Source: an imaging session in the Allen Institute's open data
# The picture on the screen sets which inhibitory cells a fidget drives hardest

A mouse at the opening stage of training sat in front of a pattern of stripes and shuffled its feet. Each shuffle raised the activity of about nine in ten inhibitory neurons in its primary visual cortex. That looks like a blanket arousal signal, but the cells did not share it equally. With one pattern on the screen, a fidget drove one group of cells harder. With the same pattern turned half a circle, it favoured another group, intermingled with the first.

The two patterns had the same orientation and earned the same water. Yet five seconds after they appeared, 43% of the inhibitory cells told them apart, more than for any two patterns at right angles. A second half-turn pair divided only 3%. Inhibitory cells in this patch of cortex could thus keep signalling the details of an unchanging image, and movement amplified that signal.

## The circuit and the experiment

Cortical inhibitory neurons come in several families, known from other work. Parvalbumin cells restrain the cell bodies of excitatory neurons, and somatostatin cells restrain their dendrites. VIP cells mainly inhibit other inhibitory cells. Layer 1, just under the surface, holds further types that sit among axons from distant brain regions.

In this five-month-old male mouse, the calcium indicator jGCaMP8s was targeted to all inhibitory neurons, so the families are mixed and cannot be named cell by cell. A two-photon microscope followed 562 cell bodies in a column 400 µm wide, at eight depths from 40 to 330 µm, about 9.5 times a second. Activity is given as the percentage change in fluorescence from a cell's baseline (ΔF/F), and differences in it as points.

For 15 minutes a striped grating stayed on the screen. Every 6 to 12 seconds it turned by a right angle, 116 times in all, and a drop of water followed about 0.13 s later whatever the mouse did. The grating took four angles: 0°, 90°, 180° and 270°. I take the gratings to be stationary, as is standard at this stage. A half turn then preserves orientation and can only alter where the light and dark stripes fall.

The mouse, head-fixed on a wheel, licked within a second of 113 changes, typically at 0.43 s. It never ran in earnest, but rocked the wheel back and forth in bouts, which I call fidgets. It calmed down markedly. It was still before 10% of changes in the first quarter of the session and before 86% in the last. Licking in advance of the change fell from about one lick a second to almost none, while the first lick after it slowed from 0.38 to 0.55 s. The mouse may have been reacting to the water itself, so none of this shows that it had learned the visual cue.

## Inhibitory cells hold the position of the stripes

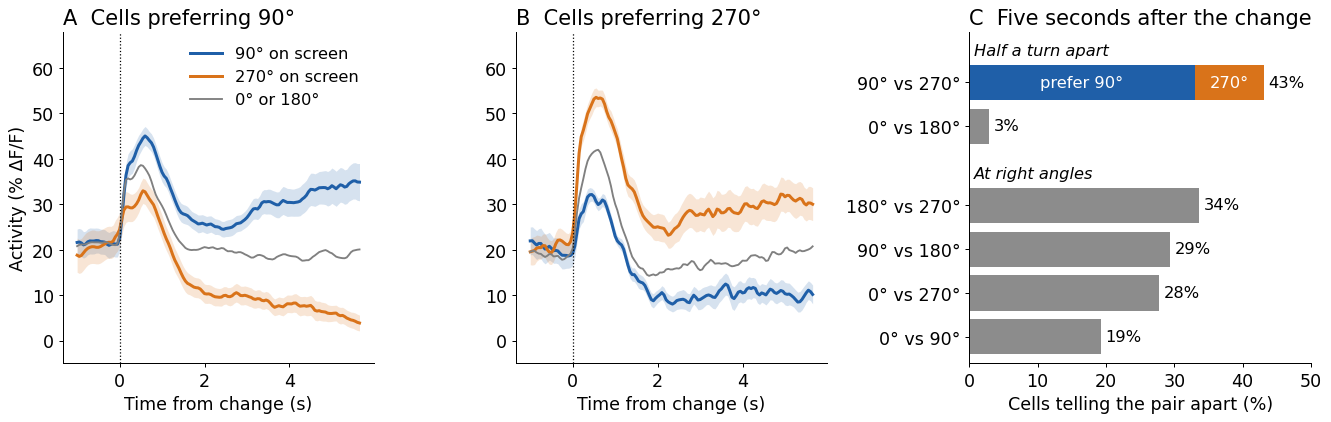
*A, B: the most selective cells (about 150 and 40), chosen on trials other than those plotted. Bands show standard errors. C: the share of all cells that distinguish each pair of gratings.*

Every change set off a burst that was over in about 1.5 s, but the cells' preferences outlasted it. During the burst, 90 cells (16%) distinguished the 90° grating from the 270° grating. Five seconds after the change, 242 cells (43%) did, against 19–34% for pairs at right angles. In estimates of spiking the early and late counts were alike (180 and 171), so the preference was present from the start. The two camps were unequal: 186 cells preferred 90° and 56 preferred 270°. Each camp sat above its level for the perpendicular gratings under one pattern, and below it under the other.

The population identified which of the two was showing on all 57 presentations, each judged from other trials. Any single depth sufficed for at least 95% accuracy. The camps formed no detectable patches, since selective cells within 50 µm of each other across the cortex agreed 67% of the time, against 66% by chance. Wheel movement and licking gave no clue to the pattern (49% correct). The difference in fluorescence was about three times larger in cell bodies than in the surrounding mesh of fibres. That mesh favoured 90° even around the 270° cells, so stray light or background glow cannot explain both camps.

The other half-turn pair behaved differently. Only 16 cells (3%) separated 0° from 180°, although the population together still reached 83%.

The probable source is the layout of the cells' receptive fields. A small patch of cortex views a small patch of screen, and a half turn can replace a light stripe there with a dark one. Mouse visual cortex is known to contain domains dominated by responses to light or to dark (Tring and colleagues, 2022). A shared view of one stripe could explain the three-to-one imbalance. My guess about the weaker pair is that its stripes were vertical, so that sideways shifts of gaze blurred their position. Neither gaze nor receptive fields were available to test this.

## Movement reaches nearly every cell, but the picture sets the dose

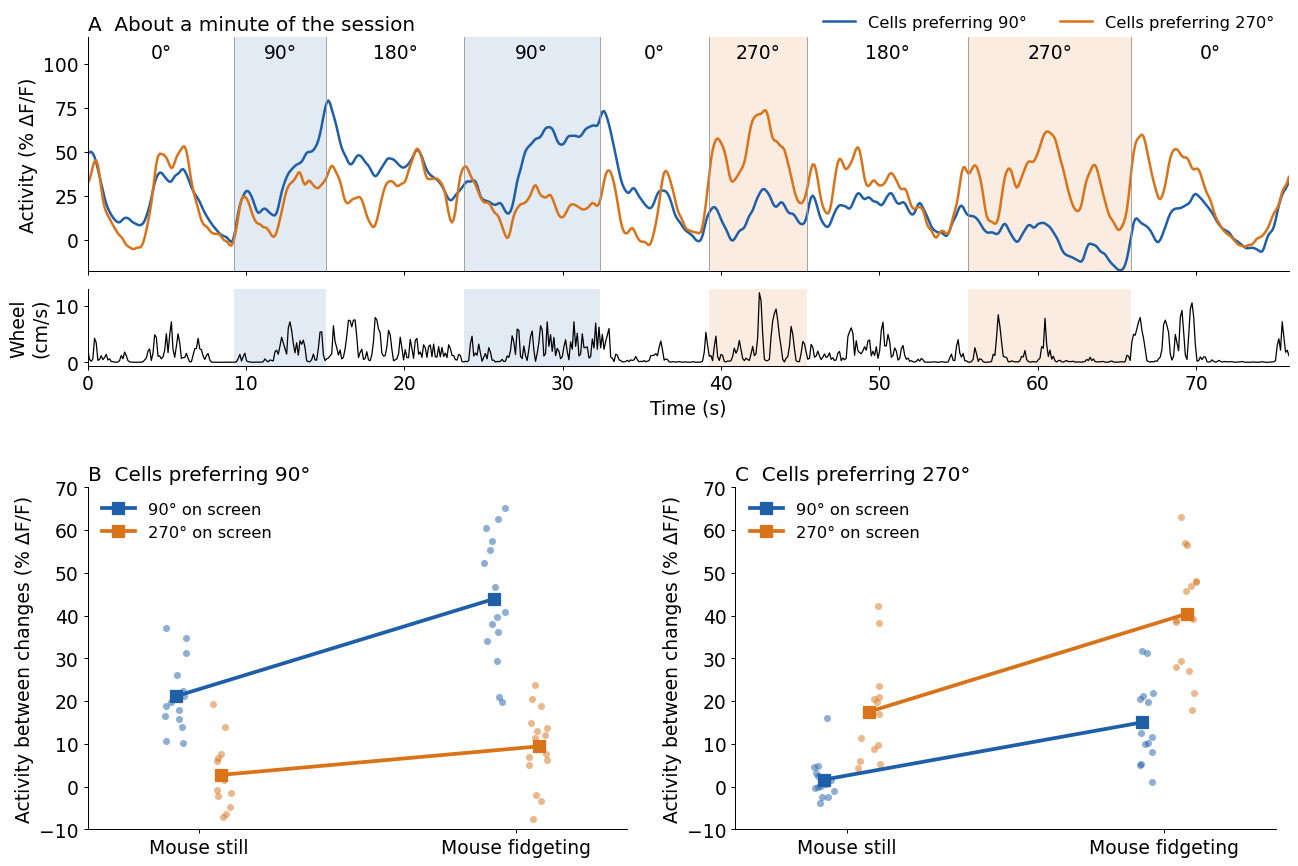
*A: the two camps during an early, restless stretch. B, C: activity from 3 s after a change until the next one. Each dot is one presentation.*

Fidgets that began well away from any change raised activity in 514 cells (91%) and reliably lowered it in none. With all surrounding glow subtracted, 84% rose and 3% fell. The average rise was 18 points, as large as the 15 points that followed a change and its reward. Cells followed wheel movement about equally at every depth, with median correlations of 0.35 to 0.41. Tissue shifting in and out of focus should brighten some cells and dim others, so it is a poor explanation for so one-sided an effect.

The size of the rise depended on the screen. Under their favoured grating, the 90° cells went from 21% in stillness to 44% during fidgeting. Under the other grating they went only from 3% to 9%. The 270° cells showed a weaker mirror image, going from 18% to 40% under their own grating and from 2% to 15% under the other. Neither camp was shut out. In a fidget's first second, each rose 21–27 points under its own grating and 13–14 under the other.

Movement thus widened the gap between the two pictures. Added over both camps, that gap stayed near 33 points from the second to the sixth second when the mouse kept still. When it fidgeted, the gap grew from 28 to 68 points. The slow divergence in the first figure therefore comes from trials in which the mouse moved.

Fidgeting was commoner early on, but the effect survived allowing for time in the session. It also appeared from moment to moment within single presentations, and in estimates of spiking. In 56 cells it was strong enough to detect individually, and in nearly all of them movement enlarged the preference the cell already had.

Other work shows that the effect of running on inhibitory cells depends on visual context, differing between darkness and visual stimulation (Pakan and colleagues, 2016). Here the relevant context was as fine as the placement of stripes, and the movement was a mere shuffle. The simplest mechanism is a common arousal input acting on cells that the picture holds at different distances from firing threshold. There is a serious rival, however. Fidgets may come with eye movements or pupil changes that refresh a stationary image on the retina. In that case part of the amplification would arise before the cortex.

## A change brings two waves, and only the second depends much on state

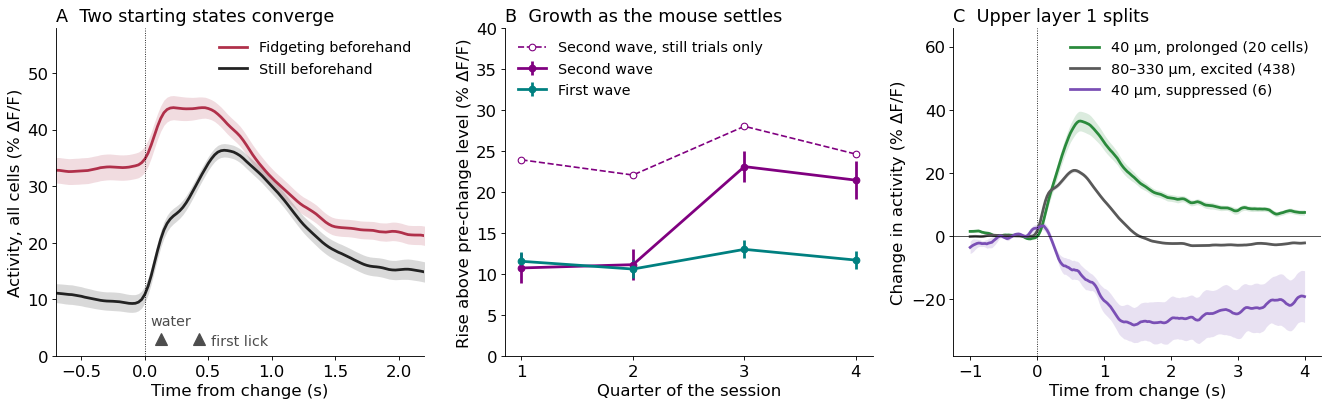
*A: mean activity around the change, split by the mouse's behaviour in the preceding two seconds. B: the two waves across the session. C: two groups of superficial cells, defined by these same responses, compared with deeper ones.*

In the second after a change, 486 cells (86%) were excited. Stricter removal of background fluorescence lowers that count, to 76% if the whole surrounding signal is subtracted. The excited cells reached half their peak at a median of 0.15 s, with the middle 80% spread from about 0.08 to 0.40 s. Their order was repeatable between separate sets of trials (correlation 0.70).

The first wave was visual. In 238 cells, activity had already risen before the water was released, and well before the wheel moved at about 0.35 s. This wave added a similar amount whatever the mouse had been doing: 13 points from stillness and 10 during fidgeting.

The second wave peaked near 0.6 s, just after the mouse lurched and began to lick. It lifted a still mouse's cells 25 points above their starting level, but a fidgeting mouse's cells only 6. The two conditions began far apart, at 10% and 33%, and had met at about 31% one second later. Across trials, the spread of population activity shrank by about 40%. The indicator had not simply hit its ceiling, because activity on some trials went far higher.

The second wave probably draws on the same arousal input as a fidget, which has little left to give when it is already engaged. Unrewarded licking bouts, which also moved the wheel, behaved much the same way. Ten that began from stillness raised activity by 20 points, and those during fidgeting by only 3. In a still mouse the wave also peaked later when the first lick came later. Reward may contribute too, as it is known to activate VIP cells throughout the cortex (Szadai and colleagues, 2022), but a rise of nearly this size needed no water.

## The second wave doubles as the mouse settles

The first wave neither faded nor grew over 116 repetitions. It measured 12, 11, 13 and 12 points in successive quarters. The second wave doubled, from 11 points in the first half of the session to 22 in the second.

That could be mistaken for a newly learned reward response. However, when the mouse happened to be still beforehand, the second wave was already 23 points in the first half, against 26 later, with no reliable trend. The growth may therefore reflect a calmer animal, in which each change has more arousing to do.

Two things keep the question open. Only ten early trials began in stillness. And the cells started from about the same level in the first and last quarters (22% and 21%), yet climbed to 33% in the first and 42% in the last. Learning, waning thirst and slow drift are all candidates for that higher peak.

## Upper layer 1 is slower, and divided

The cells at 40 µm stood apart. Those that were excited took a median of 0.28 s to reach half their peak, against 0.15 s for the deeper cells. Below this plane there was no steady progression with depth. Even the cells at 80 µm, probably near the bottom of layer 1, were fast.

Twenty of the 62 most superficial cells (32%) were still elevated 2 to 3.5 s after the change, compared with 14 of the 500 deeper cells (3%). These twenty peaked at 36 points, nearly twice the response of deeper excited cells. Their estimated spiking was over in about a second, so the long tail may be calcium left by a strong burst.

The same plane held six of the eleven cells that were suppressed in the first second (ten of 40 with stricter background removal). These six stayed low for seconds, 23 points below their starting level on average: 43 if the mouse had been fidgeting and 8 if it had been still. Spontaneous fidgets raised them by 19 points. They therefore responded in opposite directions to a self-generated movement and to a rewarded change, although the mouse moved in both cases.

Layer 1 cells marked by the protein NDNF are known to give prolonged inhibition to the dendrites of excitatory neurons (Abs and colleagues, 2018). A plausible guess is that the slow, strongly driven cells are of this kind and also inhibit their six neighbours. The recording shows no connections, and six cells are a small sample.

## Some cells are held down by the gratings

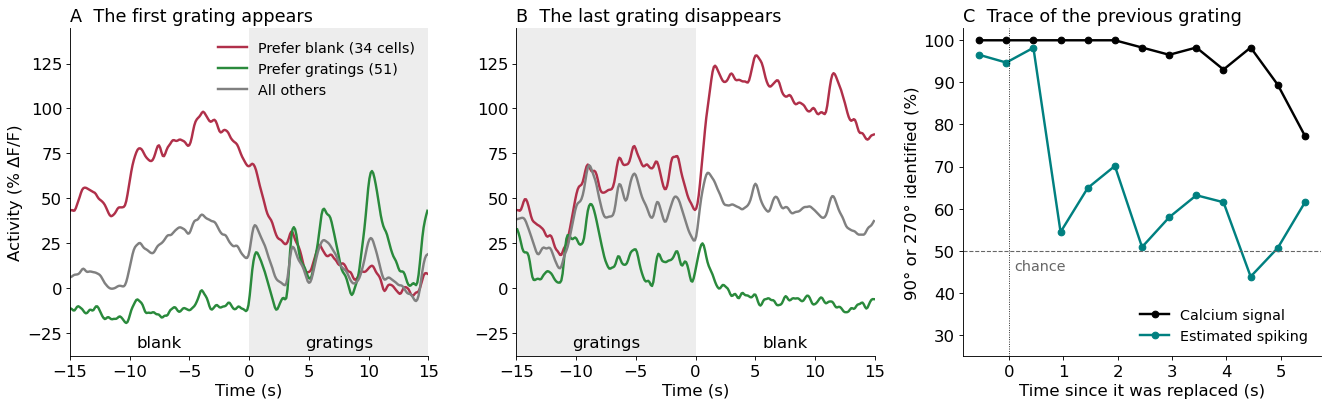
*A, B: activity as the gratings begin and end, in groups defined by these same two blank periods. C: how well the population identifies a grating that has already been replaced.*

Suppression after a change was common, but mostly late. A quarter of the cells (140) fell below their starting level 2 to 3.5 s afterwards, and 92 of those had first been excited. The dip averaged 24 points if the mouse had been fidgeting and just 1 point if it had been still. Slowing of the wheel explains at most part of it. At matched movement, these cells were still about 14 points lower than late in a presentation. Drinking may interrupt their movement-related drive, or other cells may inhibit them.

Another kind of suppression appeared at the edges of the session, when the screen was presumably blank for about 20 s. In both blank periods, 34 cells (6%) were more active than in 95% of equally long stretches with gratings. The whole population was unusually active in the closing blank, so about half that many could have qualified by coincidence. Still, responses to the two blanks agreed across all cells (correlation 0.55). The 34 had a median activity of 61% in the opening blank, 17% through the gratings and 100% in the closing blank. When the last grating vanished they rose about 70 points within two seconds, with the mouse motionless, while the bulk of the population rose about 20. Another 51 cells (9%) showed the opposite preference.

The blank-preferring cells lay at every depth, and most of them still gave a brief positive response to a change. A cell could thus be excited by the turn of a grating and held down by its continued presence. VIP cells are known to be suppressed by high-contrast gratings, probably through somatostatin cells (Millman and colleagues, 2020), which makes them the natural candidates. The evidence here rests on just two blank periods.

## The previous grating lingers, perhaps only as calcium

After a 90° or 270° grating was replaced, the population still revealed which it had been with 97% accuracy more than four seconds later. The gap between the camps kept its sign, halved in about 1.4 s, and had nearly gone by five seconds.

This need not be a short-term memory. Estimated spiking identified the grating currently on the screen with 98% accuracy five seconds after its onset. It identified the departed grating equally well during the burst, but fell to 44–70% from about one second on. Slow clearance of calcium is the simplest explanation. However, the spike estimate discounts any signal fading at about this rate, and it still kept a quarter of the gap from 1 to 3 s, so fading firing may contribute.

The 90° cells jumped by 18 points when released from the 270° grating, and by 10 when leaving their favoured one. The 270° cells likewise tended to jump further after the grating they disfavoured. No rebound is needed to explain this, since the larger jump began from a much lower level and ended lower too. The time elapsed since the previous change had no detectable effect on either wave.

## What this session suggests

In this one mouse, inhibitory cells shared a fast visual response to change and a slower signal tied to the animal's state. In the long intervals between changes many divided according to the exact image, and movement deepened the division. An average over all cells, or over gratings of the same orientation, would hide most of that structure.

Excitatory neurons were not recorded, so the consequence is a guess. If the two camps contact different targets, arousal would strengthen a different pattern of inhibition for each scene, already at the start of training and for images that predict exactly the same reward.

